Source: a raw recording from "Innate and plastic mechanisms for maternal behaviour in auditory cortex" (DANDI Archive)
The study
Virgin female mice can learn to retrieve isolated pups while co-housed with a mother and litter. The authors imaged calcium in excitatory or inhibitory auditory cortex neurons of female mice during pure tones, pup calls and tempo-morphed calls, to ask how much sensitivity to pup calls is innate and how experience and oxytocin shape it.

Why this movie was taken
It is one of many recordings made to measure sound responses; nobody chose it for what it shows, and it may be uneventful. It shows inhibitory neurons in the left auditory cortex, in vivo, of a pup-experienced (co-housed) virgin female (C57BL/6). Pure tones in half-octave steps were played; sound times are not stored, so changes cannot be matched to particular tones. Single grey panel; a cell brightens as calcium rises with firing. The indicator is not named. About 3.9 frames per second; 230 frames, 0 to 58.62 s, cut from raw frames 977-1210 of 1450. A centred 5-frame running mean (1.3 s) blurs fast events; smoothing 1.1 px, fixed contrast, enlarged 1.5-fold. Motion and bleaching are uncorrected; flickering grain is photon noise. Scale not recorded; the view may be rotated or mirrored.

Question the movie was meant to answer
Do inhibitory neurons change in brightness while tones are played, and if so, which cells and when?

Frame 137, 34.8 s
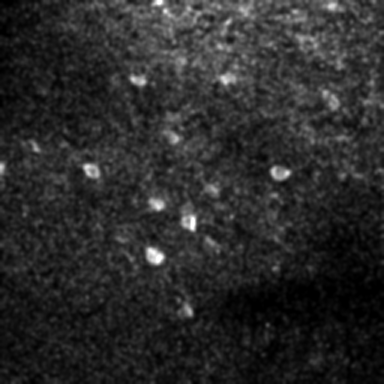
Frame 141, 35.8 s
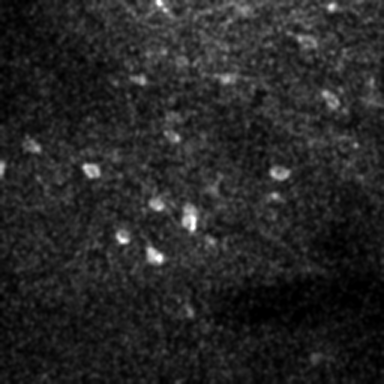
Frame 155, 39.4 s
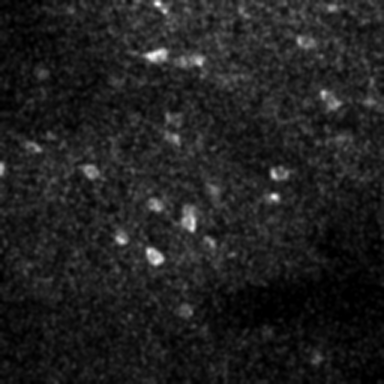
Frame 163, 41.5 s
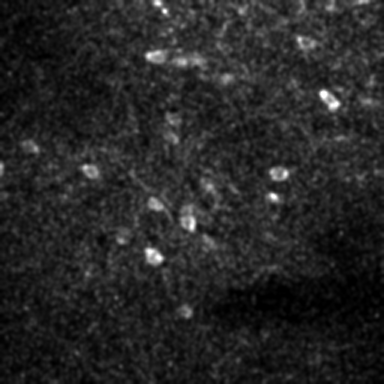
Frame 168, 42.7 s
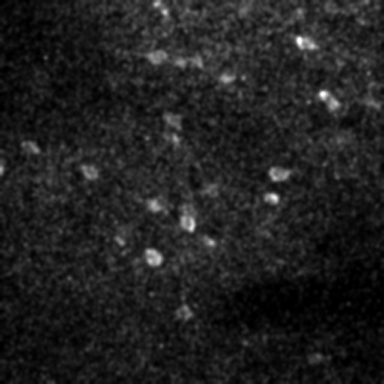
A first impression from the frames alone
Graded regional neuropil surges recur in the same territory and could mark a tonotopic or afferent domain. Seen: neuropil near the far edge brightens much more than the opposite side at 34.8-35.1 s and again at 50.7-51.7 s, with weaker brightening there near 4.9 s and 20-24 s. The same region leads each time and there is a gradient across the field. Established: auditory cortex is tonotopically organised, and the movie was taken during half-octave tones. Inference: a repeated preferred-frequency tone is one explanation for a fixed territory, beside arousal, movement and a neurite-rich layer tilted into focus. The gradient direction is testable without identifying single cells.

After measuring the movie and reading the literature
One edge flares, but sometimes the other leads
In one mouse hearing tones, the mesh of fine nerve fibres along one edge of the imaged patch of auditory cortex brightened about two to five times more than the opposite side in 6 of 13 flares, while the opposite side led in 6 others; whether tones, spontaneous activity, movement or a small focus shift caused this cannot be settled without the sound times.

The deciding tests, against the sound log, a behaviour video, a z-stack and a tonotopic map, cannot be run here. What follows is a description with a tentative cause.

Between the labelled inhibitory neurons lies a mesh of fine processes. In the main movie it flared 13 times. The top of the field led by at least 1.5-fold in 6 and the bottom led in 6; one was nearly even. The strongest top-led flares were 0.52 against 0.11 (34.8 s) and 0.54 against 0.15 (51.5 s). The contrast is reproducible in independent halves of the pixels (r = 0.985) and survives changes of mask, black level and comparison region. So the graded flare is real as a brightness change, but the claim that one region leads each time is wrong.

A 2-fold top lead occurred in 4 of 13 main flares and in 0 of 40 in five other movies, including 0 of 10 in the same field during pup calls. Uneven flares in other directions appeared in 4 of the 5.

Could they be tone responses? Recordings from three mice suggest a 5.12 s beat: it ranked first of 17 periods in 5 of 5 EV movies, with a shared phase in four (p = 0.021). Rise-time permutations supported it in 3 of 5, not in this movie. On that inferred clock, top-led flares begin further from the beat than the rest (5.8 against 2.7 frames, p = 0.052). Against a purely spontaneous reading, they cluster at about 3.6 s after the beat (R = 0.71, p = 0.042, n = 6), though period 14 fits them better than 20. A late or anticipatory sound link, or a wrong clock, is therefore open. The large top-leaning pup-call flares in the same field come on the beat, which also cuts against the territory being non-auditory.

Focus shift is not excluded either. Top texture changed slightly beyond normal (0.62, null 5th percentile 0.63) while 86-90% of top pixels brightened; flare texture matched neither the slow drift nor resting structure. The running mean blurs fast motion. It smears timing by about 1.3 s but would not create a side-to-side difference.

My best guess, at about 45%, is local ongoing or movement-linked activity; tonotopic or afferent and focus accounts get about 20% each. The nearest work I opened, PMC9534770, already separates ongoing from evoked assemblies in awake auditory cortex. What remains is a small descriptive case, in inhibitory neuropil, from a 58 s clip of one field. The source paper could not be read.

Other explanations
(1) Tone-preferring or afferent domain, including a delayed response: about 20%. For: graded territory; top-led flares cluster in phase (p = 0.042); in the same field the large pup-call flares at 1.0 and 31.7 s (half-rise phase 3) are top- and right-leaning (top/bottom 1.5 and 1.7, left/right 0.7). Against: the cluster is about 3.6 s after the inferred beat, while likely sound responses start within about 3 frames. Needs the stimulus log. (2) Focus shift of a neurite-rich layer: about 20%. For: top texture changed slightly more than usual (0.62, null 5th percentile 0.63); new neurites and cells become visible during flares; fine texture of the flares does not match resting texture (r -0.23 to -0.02); z motion is uncorrected. Against: 86-90% of top pixels brighten and about 1-1.5% dim by more than 20 units; flare texture does not match the clip's slow drift (r -0.19 to 0.08), though a fast shift could differ from that drift; in-plane change at most 0.4 px at 34.8 and 51.5 s, but 1.4 px at 4.9 s. (3) Other, such as a sound-triggered twitch, or a mixture: about 15%. Saturation (0.01%), a single global gain change and display scaling cannot make the side-to-side contrast; bleaching cannot make transient, reversing flares.

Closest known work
Nearest: PMC9534770 (passages opened): layer 2/3 of awake mouse auditory cortex has population events in silence and during sound, with ongoing and evoked assemblies distinct. Same: flares outside sound responses. Differs: neuronal somata with neuropil subtracted; no regional neuropil gradient in the passages read. PMC5519560 (passages opened): V1 neuropil fluctuations coherent, falling about 11% over 200 um; differs in area, label and flatness; our scale is unknown, so steepness cannot be compared. PMC12866753 (passages opened): spontaneous and evoked activity occupy separate subspaces. PMC13326863 (passages opened): spontaneous whisking modulates 6.3% of excitatory auditory cortex neurons; a movement lead, other cell type. PMC7269667 (passages opened): neuropil signal can introduce apparent tonotopic order. PMC5614559 (abstract only): thalamic axons locally mixed, globally tonotopic. PMC10216262 (abstract only): arousal and SOM cells. Left as new: only a description of uneven, reversing neuropil flares in inhibitory-labelled tissue, from short clips.

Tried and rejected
Corrections to my first version: 'two to eight times' was wrong (about two to five); 'scattered phases' was wrong (they cluster); two surges within one interval (raw 1113, 1116) may be one flare split by deconvolution and is dropped; EV40 is not uniform (left/right up to 2.2 and right-led down to 0.2); the claim that known cells stay in place was not measured and is dropped; the gradient fits in a check had contaminated baselines and are not used. Negative or adverse tests: off-beat top lead not significant in rec_15980540 (p = 0.27) or rec_15980548 (p = 0.63); in rec_15980548 the large top-leaning flares are on the beat, opposite to the main movie; no clock in NV28 (p = 0.95). Top-minus-bottom vs dy, dx, drift speed, vessel: r = -0.17, 0.23, -0.11, -0.11. Fine texture is only weakly shared among top-led flares (r 0.11-0.29). Processing: a 5-frame running mean smears timing by about 1.3 s and can merge flares, and hides fast motion; it cannot create the spatial contrast. Deconvolution can split or sharpen peaks. A 58 s excerpt of about 371 s gives few flares and could overstate the pattern. Single-plane imaging, so no projection. Thresholds and phase windows were chosen after seeing the traces and the p values are uncorrected.

